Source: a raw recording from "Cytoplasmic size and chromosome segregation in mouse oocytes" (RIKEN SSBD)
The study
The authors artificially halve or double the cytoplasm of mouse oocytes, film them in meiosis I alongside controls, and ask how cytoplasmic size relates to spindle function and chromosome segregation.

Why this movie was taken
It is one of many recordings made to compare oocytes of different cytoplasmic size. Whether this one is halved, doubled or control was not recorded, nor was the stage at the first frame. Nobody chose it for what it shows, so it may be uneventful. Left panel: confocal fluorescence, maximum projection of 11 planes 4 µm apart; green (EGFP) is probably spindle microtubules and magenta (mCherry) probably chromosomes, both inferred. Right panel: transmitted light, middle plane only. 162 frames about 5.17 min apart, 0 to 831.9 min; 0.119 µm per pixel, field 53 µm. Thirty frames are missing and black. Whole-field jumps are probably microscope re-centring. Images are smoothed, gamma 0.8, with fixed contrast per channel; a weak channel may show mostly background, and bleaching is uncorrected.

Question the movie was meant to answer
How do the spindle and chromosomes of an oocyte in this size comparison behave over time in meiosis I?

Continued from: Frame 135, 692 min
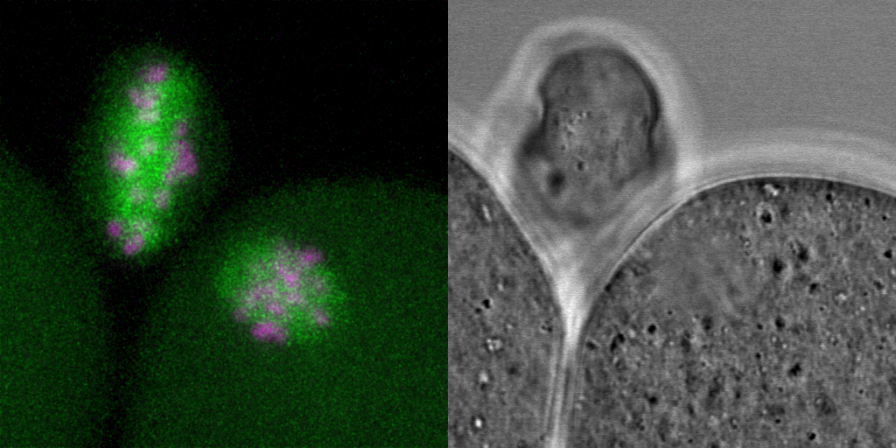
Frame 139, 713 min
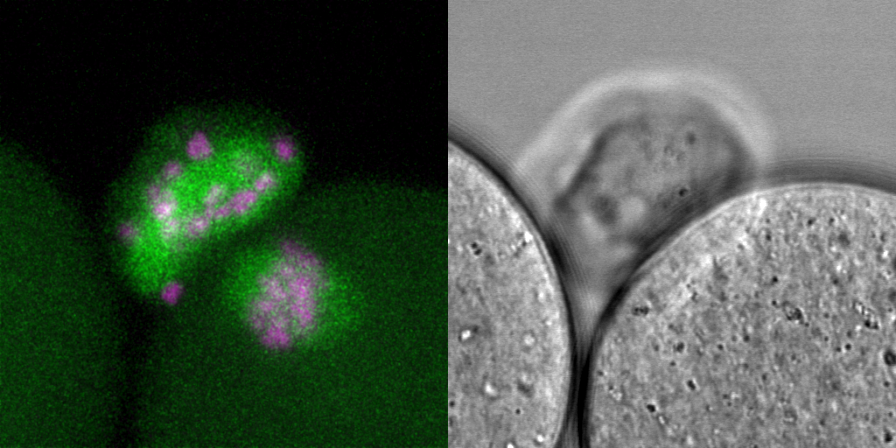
The oocyte's meiosis II spindle remains foreshortened, probably turned slightly toward a side view at 713 min. The chromatin keeps its rounded patch, about 12 µm across, until 703 min. At 713 min it looks more band-like, about 9 by 13 µm, with microtubules projecting from both sides, but the array is still only about 17 µm long, against 21 µm when seen from the side at 656 min. The change is small, so alignment remains uncertain, and sister chromatids have not visibly separated.

The polar body's array keeps its length of about 24 µm, but its chromosomes do not gather into a plate. One stays at the inner tip from 698 min, and others lie at the flanks and opposite end, which would fit weak or unbalanced kinetochore attachments. The array's outer end looks bent at 703 min, then its axis tips roughly 40° toward the oocyte by 713 min as the polar body leans over. The middle plane also changes in this step, so the polar body rolling or settling against the oocyte is likelier than its spindle turning within it.

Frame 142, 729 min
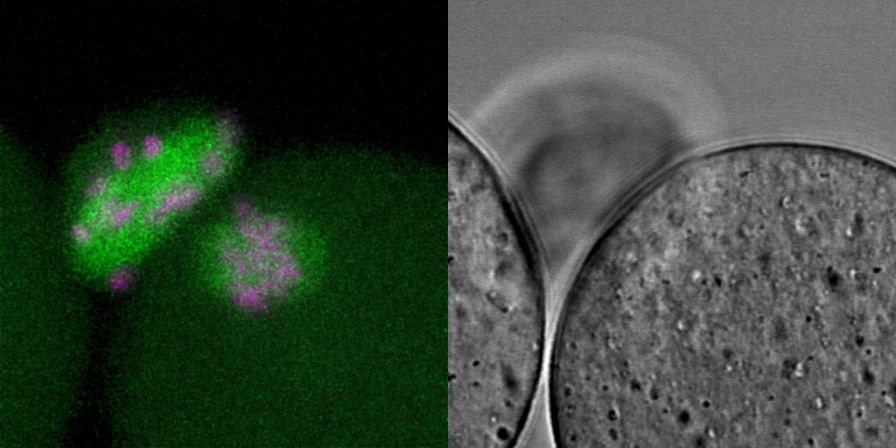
The polar body's microtubule array straightens into a more spindle-like shape, but its chromosomes still do not align. The bent outline at 713 min becomes a smooth, tapered body by 729 min, about 24 µm long and 10 to 12 µm wide, so antiparallel sliding and crosslinking probably hold its bipolar form, although a change of viewing angle could add to the straightening. Chromosomes remain along both flanks and at or near both tips. The one at the inner tip dims at 718 min and is distinct again at 729 min, more likely through depth than movement. A plate still missing more than 30 minutes after elongation supports weak or unbalanced kinetochore attachment.

The oocyte's meiosis II spindle stays close to an end-on view: its chromatin, an irregular open band at 718 min, is a rounded patch about 10 by 13 µm at 729 min, surrounded by a thin rim of microtubules only about 15 µm across. The more band-like look at 713 min was slight and temporary. Alignment remains unjudgeable, and anaphase II is not evident, consistent with metaphase II arrest.

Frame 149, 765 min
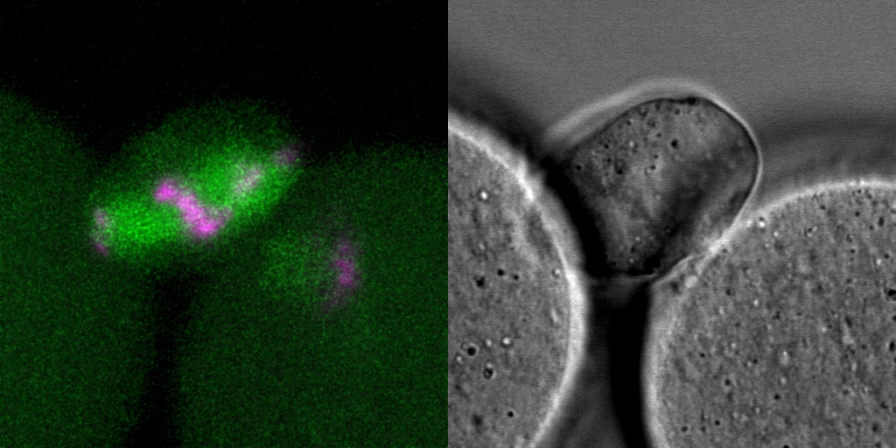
The polar body's chromosomes are finally congressing, so its array now works as a metaphase-like spindle, although alignment is incomplete. Scattered bodies begin to cluster near the middle by 739 min, form a band by 744 min, and condense into an oblique plate about 9 by 3 µm by 765 min. Chromosomes remain at or near both tips. This revises the suggestion of generally weak attachment: most sister kinetochores have probably gained balanced, opposing attachments, helped by motors such as CENP-E, while a few have not. The array stays about 22 to 25 µm long throughout, so elongation again came well before congression. Anaphase is not visible.

The oocyte's meiosis II spindle remains foreshortened, with a rounded or slightly oval chromosome patch, until about 749 min. Its crescent at 754 min and narrow band at 765 min come as its chromatin signal drops steeply and the focus moves to the polar body. The spindle is therefore probably partly outside the imaged volume, and these shapes show neither a turn nor an aligned plate. The dimming need not mean disassembly.

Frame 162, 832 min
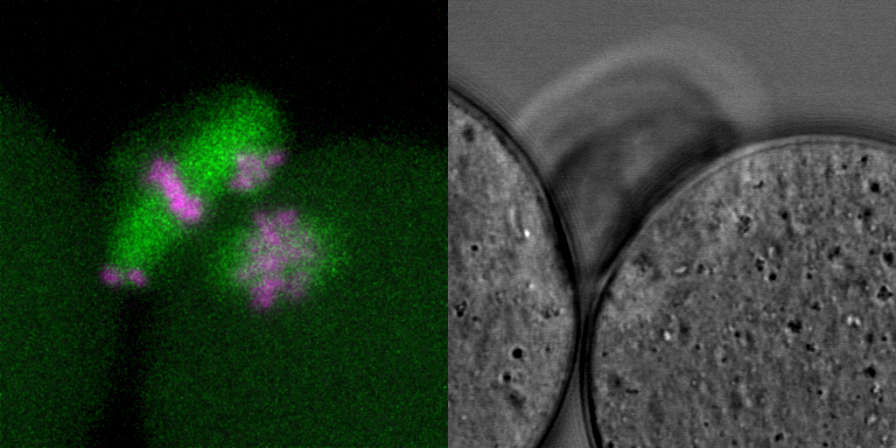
The polar body settles into a stable metaphase with persistent misalignment. Most chromosomes stay in a compact plate, about 9 by 3 µm at 832 min, while small clusters remain at or near both ends. After more than an hour they have not joined it, so these probably have faulty attachments, such as both sisters tied to one pole, rather than simply arriving late. The array lengthens slowly, from about 25 µm at 765 to 770 min to about 28 µm by 811 to 822 min, partly perhaps through reduced tilt. The plate has not split, so this is not anaphase; inherited CSF/Emi2 activity or a checkpoint could be holding it.

The oocyte's meiosis II spindle is clearly visible again by 770 min, supporting the earlier view that its dimming was optical. Its chromosomes vary between a rounded patch and a somewhat narrower band, as at 791 to 796 and 822 min, with microtubules on both sides. The array measures only 15 to 18 µm, so it probably stays partly end-on, tilting a little beside the polar body. No sister separation or second polar body appears, consistent with metaphase II arrest at the recording's end.

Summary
This mouse oocyte builds its spindles without centrioles, around its chromosomes. Starting near nuclear envelope breakdown (0 min), it grows local microtubule arrays that merge and become a ball by 72 min. The ball elongates into a bipolar spindle about 30 µm long by 103 min. Bivalents congress more slowly, forming a loose central band by 191 min and a near-metaphase plate by 227 min, while the spindle shortens to about 23 µm by 264 min. The oocyte then stays in metaphase-like alignment for about five hours while its spindle turns repeatedly and comes to lie off the oocyte's widest plane, probably toward cortex in depth. Homologues begin separating between 548 and 553 min, probably through separase, which is not labelled. They are about 22 µm apart by 568 min, when a polar body of ordinary proportion has formed. The central spindle narrows, and its bridge is broken by 636 min. The oocyte assembles a bipolar meiosis II spindle by 651 to 656 min, without visible chromosome decondensation. The polar body builds its own array by 687 to 692 min and a partial plate by 765 min. Neither spindle visibly enters anaphase II by 832 min, consistent with metaphase arrest.

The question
The movie answers this partly. For one oocyte it clearly shows spindle assembly preceding congression (72 to 227 min), spindle shortening as the plate forms (191 to 264 min), long metaphase with single bivalents shifting (372 to 429 min), and fast anaphase without visible lagging chromatin (553 to 568 min). Segregation accuracy remains unknown: chromosomes overlap, cannot be counted, and one small body lay off the plate at 548 min and poleward at 553 min with no resolved partner. The movie cannot show an effect of cytoplasmic size. The condition is unrecorded; the measured diameter of about 58 µm only hints at halving. Three other recordings of the set show oocytes of about 55 to 62 µm in two cases and 65 to 70 µm in the third, but their conditions are unrecorded too. Alignment and distance to the cortex are uncertain wherever the spindle tilts or moves in depth.

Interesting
1. The polar body forms a metaphase-like spindle, yet chromosome clusters remain near both ends (687 to 832 min). Its cytoplasm may retain meiotic activity but correct attachments poorly. The array is clear; the cause is a guess. Compare polar bodies of different sizes, with kinetochore, Mad2 and CDK1-activity markers.

2. Two granule-poor bulges flank the cleft at 558 min, and the inner one then shrinks. Both chromosome sets were probably close enough to activate cortex lying over the spindle in depth. The polar body is still only about 35 to 40% of the oocyte's width, no more than in control oocytes (PMC7341875), so outward movement after anaphase onset, known in other mouse oocytes (PMC6168559), may have restored the unequal division. I am fairly sure of the bulges and size, less of the cause. Image whole oocytes in 3D with F-actin and myosin labels, and displace the spindle.

3. Bipolarity takes 10 to 15 minutes from the microtubule ball in meiosis II, against roughly 30 minutes in meiosis I. In other mouse oocytes, meiosis II cytoplasm holds more Prc1 and supports rapid, kinetochore-independent bipolarization (PMC7253481); recycled pole material could add to this. I am fairly sure of the difference in this cell. Photoconvert tubulin at telophase, measure Prc1, and repeat across oocytes.

